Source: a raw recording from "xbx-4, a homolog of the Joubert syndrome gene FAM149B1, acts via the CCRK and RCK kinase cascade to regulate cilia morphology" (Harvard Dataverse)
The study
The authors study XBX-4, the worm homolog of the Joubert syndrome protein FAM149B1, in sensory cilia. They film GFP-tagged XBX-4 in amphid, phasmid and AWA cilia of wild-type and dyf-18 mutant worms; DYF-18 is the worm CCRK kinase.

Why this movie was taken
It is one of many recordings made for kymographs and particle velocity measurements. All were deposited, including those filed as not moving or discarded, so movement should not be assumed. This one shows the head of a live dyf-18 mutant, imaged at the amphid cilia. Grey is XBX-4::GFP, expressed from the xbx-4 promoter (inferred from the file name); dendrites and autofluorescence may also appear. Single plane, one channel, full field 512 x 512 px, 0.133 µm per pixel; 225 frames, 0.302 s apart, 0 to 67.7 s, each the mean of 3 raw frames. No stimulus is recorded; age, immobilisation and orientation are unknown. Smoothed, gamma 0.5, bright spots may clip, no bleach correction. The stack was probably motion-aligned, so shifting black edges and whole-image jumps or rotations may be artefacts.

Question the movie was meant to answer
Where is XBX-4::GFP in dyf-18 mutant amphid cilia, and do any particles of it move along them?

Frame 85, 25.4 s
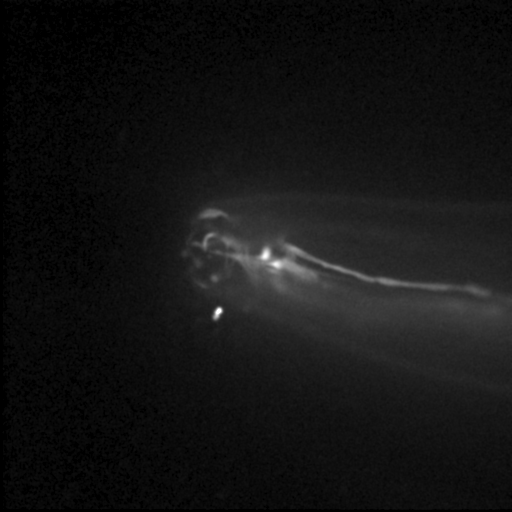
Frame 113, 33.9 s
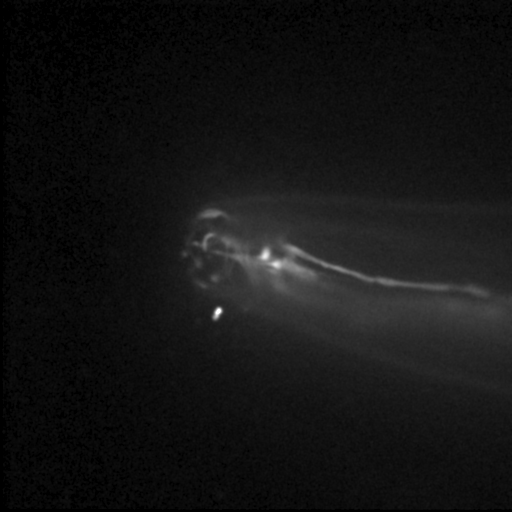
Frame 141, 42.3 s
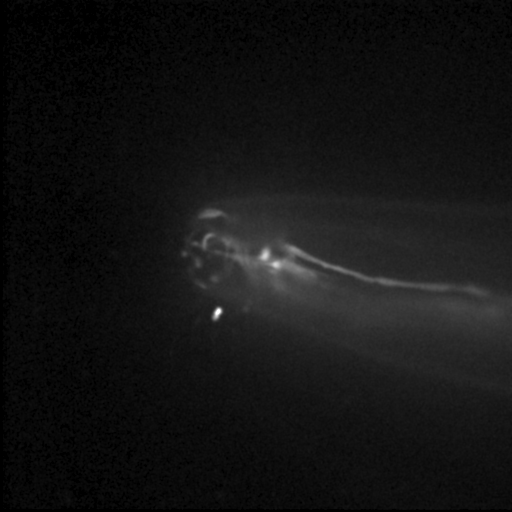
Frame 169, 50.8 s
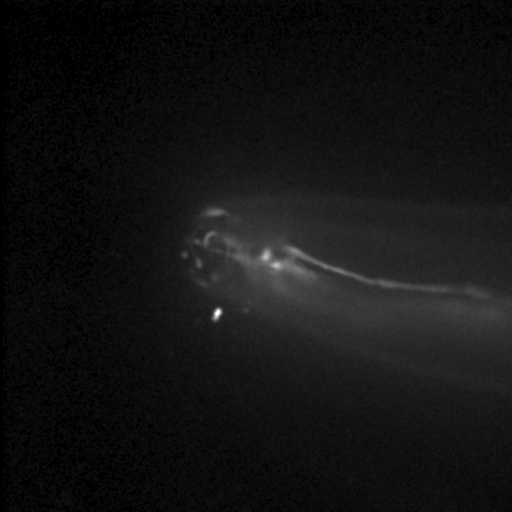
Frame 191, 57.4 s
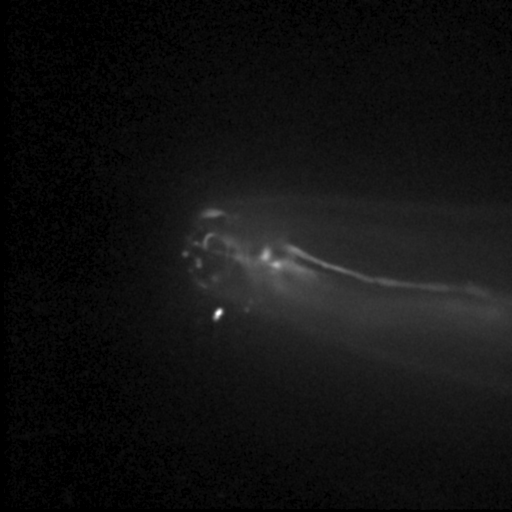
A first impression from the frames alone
Repeated one-way rearward XBX-4::GFP trails leave the presumed ciliary base region. Per the notes, from about 35 s successive faint trails leave the patch region and travel rearward at about 0.4 to 0.5 µm/s over as much as 5 to 6 µm. They are not visible by eye in the contact sheets. Delivery toward the cilium would be expected to run forward, so a one-way rearward stream is unexpected. Two readings are open: motor-driven return of XBX-4 into a dendrite, or anterograde movement along a cilium or ectopic projection that bends back from the bundle. In other work, slow IFT by kinesin-II in worm cilia has a similar speed, and dyf-18/dyf-5 mutants have altered kinesin-II/OSM-3 behaviour. The speed therefore allows the bent-cilium reading without proving it.

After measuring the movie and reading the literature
XBX-4 cargo streams backward along a hidden fibre
In one mutant worm (one of one recording at the right focus), faint packets of a cilium protein travel away from the nose along a thin track about 8 micrometres long at a slow motor-like speed; whether the track is a backward-pointing cilium or something else is untested.

What cannot be tested comes first. One animal shows this, none of five other movies repeats it convincingly, and no marker identifies the structure or its polarity. The stream itself is real; its cause is inference.

On non-registered frames, kymographs show parallel diagonals running away from the nose. The velocity spectrum peaks at 0.44 um/s in each of four time windows. From frame 73 to 166 the correlation is about 0.25, against at most 0.05 in 100 frame shuffles and 0.1 or less on parallel lines. An automatic count found three rearward trails and no forward ones. The early window is weaker (0.077), and there the bright strand showed more rearward bias than the track. Averaging, smoothing and alignment do not explain one-way diagonals confined to one line; alignment jumps show as horizontal bands.

The first reader's route and timing need correction. Trails are clear from about 12 s to 58 s. They run from the front end, or fork, of the thick bright strand through the dark gap beside it for 7-8 um, not simply out of the basal patch.

What carries them? Length, one-way traffic and speed fit slow anterograde IFT in a cilium that points backward; I put this at about 50%. The normal bundle in the same movie holds weak nose-ward movement at about 0.35 um/s, a similar but not identical speed. Against this reading, a cilium should also have return traffic. One spectrum hinted at it near 1 um/s, but a retest did not support it.

Transport down a thin dendrite is the main rival. Signal stops at about 8 um, but the process may leave focus. Published modelling uses 1.5 um/s for dendritic cargo. A rearward-displaced cilium seen from tip to base, or a normal neighbouring process, also remains possible.

Movie 118 shows what appears to be the same animal at another focus, without the stream. Movie 129 has a weak, unaccepted candidate. Wild-type 136 is quiet; 128 and 139 are spoiled by motion. No link to dyf-18 can be claimed.

The source paper could not be opened; its dataset concerns XBX-4::GFP movement and velocities, so movement itself is not new. The nearest paper opened, PMC9300729, describes motor-driven cargo in normally oriented cilia; PMC4263411 reports posteriorly shifted amphid cilia in nphp-2 mutants. What may be new is only the rearward direction and route of slow XBX-4 traffic in this animal. A transition-zone marker with a labelled IFT protein, in single neurons of dyf-18 and wild type, would decide it.

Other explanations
(1) Rearward motor transport down a thin dendrite, about 25%. For: thin lines continue rearward when focus changes at the end, so an 8-um end may be focal. Against: the dendritic speed modelled in PMC9300729 is 1.5 um/s, and dendritic lines there run toward the ciliary base; no inbound traffic detected here.
(2) A cilium displaced rearward, base near (330,277), tip near the fork, so that the stream is retrograde IFT, about 12%. For: posteriorly shifted amphid cilia exist in nphp-2 mutants (PMC4263411). Against: retrograde IFT is usually nearer 1 um/s (established knowledge) and the anterograde stream would be missing.
(3) A normal process of another sense organ or the other amphid crossing here, about 10%. For: several processes meet at the fork. Against: none seen in 136, but anatomy is not matched.
(4) Alignment, drift or aliasing artefact, about 3%. Against: sub-pixel drift is too slow for 1 px/frame trails; parallel lines and shuffles do not reproduce them. For: the bright strand shows some rear bias in early frames.

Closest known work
Nearest opened, PMC9300729 (passages): single-molecule OCR-2 in phasmid cilia; kinesin-II entry, hand-over to OSM-3, IFT-dynein return; dendritic lines run toward the base. Same: directed cargo movement at a cilium. Differs: other protein, normally oriented cilium.
PMC4263411 (passages): nphp-2 mutants have posteriorly shifted amphid cilia. Same: abnormal position. Differs: other genes; the passages read show no moving cargo.
PMC9391949 (opened): dyf-18 and dyf-5 loss elongates cilia, partly through IFT. Differs: no movies and no backward cilia.
PMC11217292 (passages): hyperactive OSM-3 is absent from cilia and found at tips of aberrant neurites; dyf-5 mutations suppress this. Differs: other cargo and site.
PMC13126320 (passages): xbx-4 behaviour.
PMC8692433 (source): could not be opened.
Left as possibly new: only the rearward direction and route of slow XBX-4::GFP traffic, in one dyf-18 animal.

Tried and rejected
Kymographs along the bright strand and through the patch: no clear stream. Rigid sub-pixel registration was unstable, so raw frames were used. First multi-movie script returned nothing. A second failed to recover the known stream, so its negatives were discarded. A third recovered it (265-px rearward blob) but also marks similar blobs elsewhere, so it only points to candidates. A possible 1 um/s forward counterflow did not survive the retest. The candidate in 129 was not accepted. Not run: control-line spectra for frames 1-66.

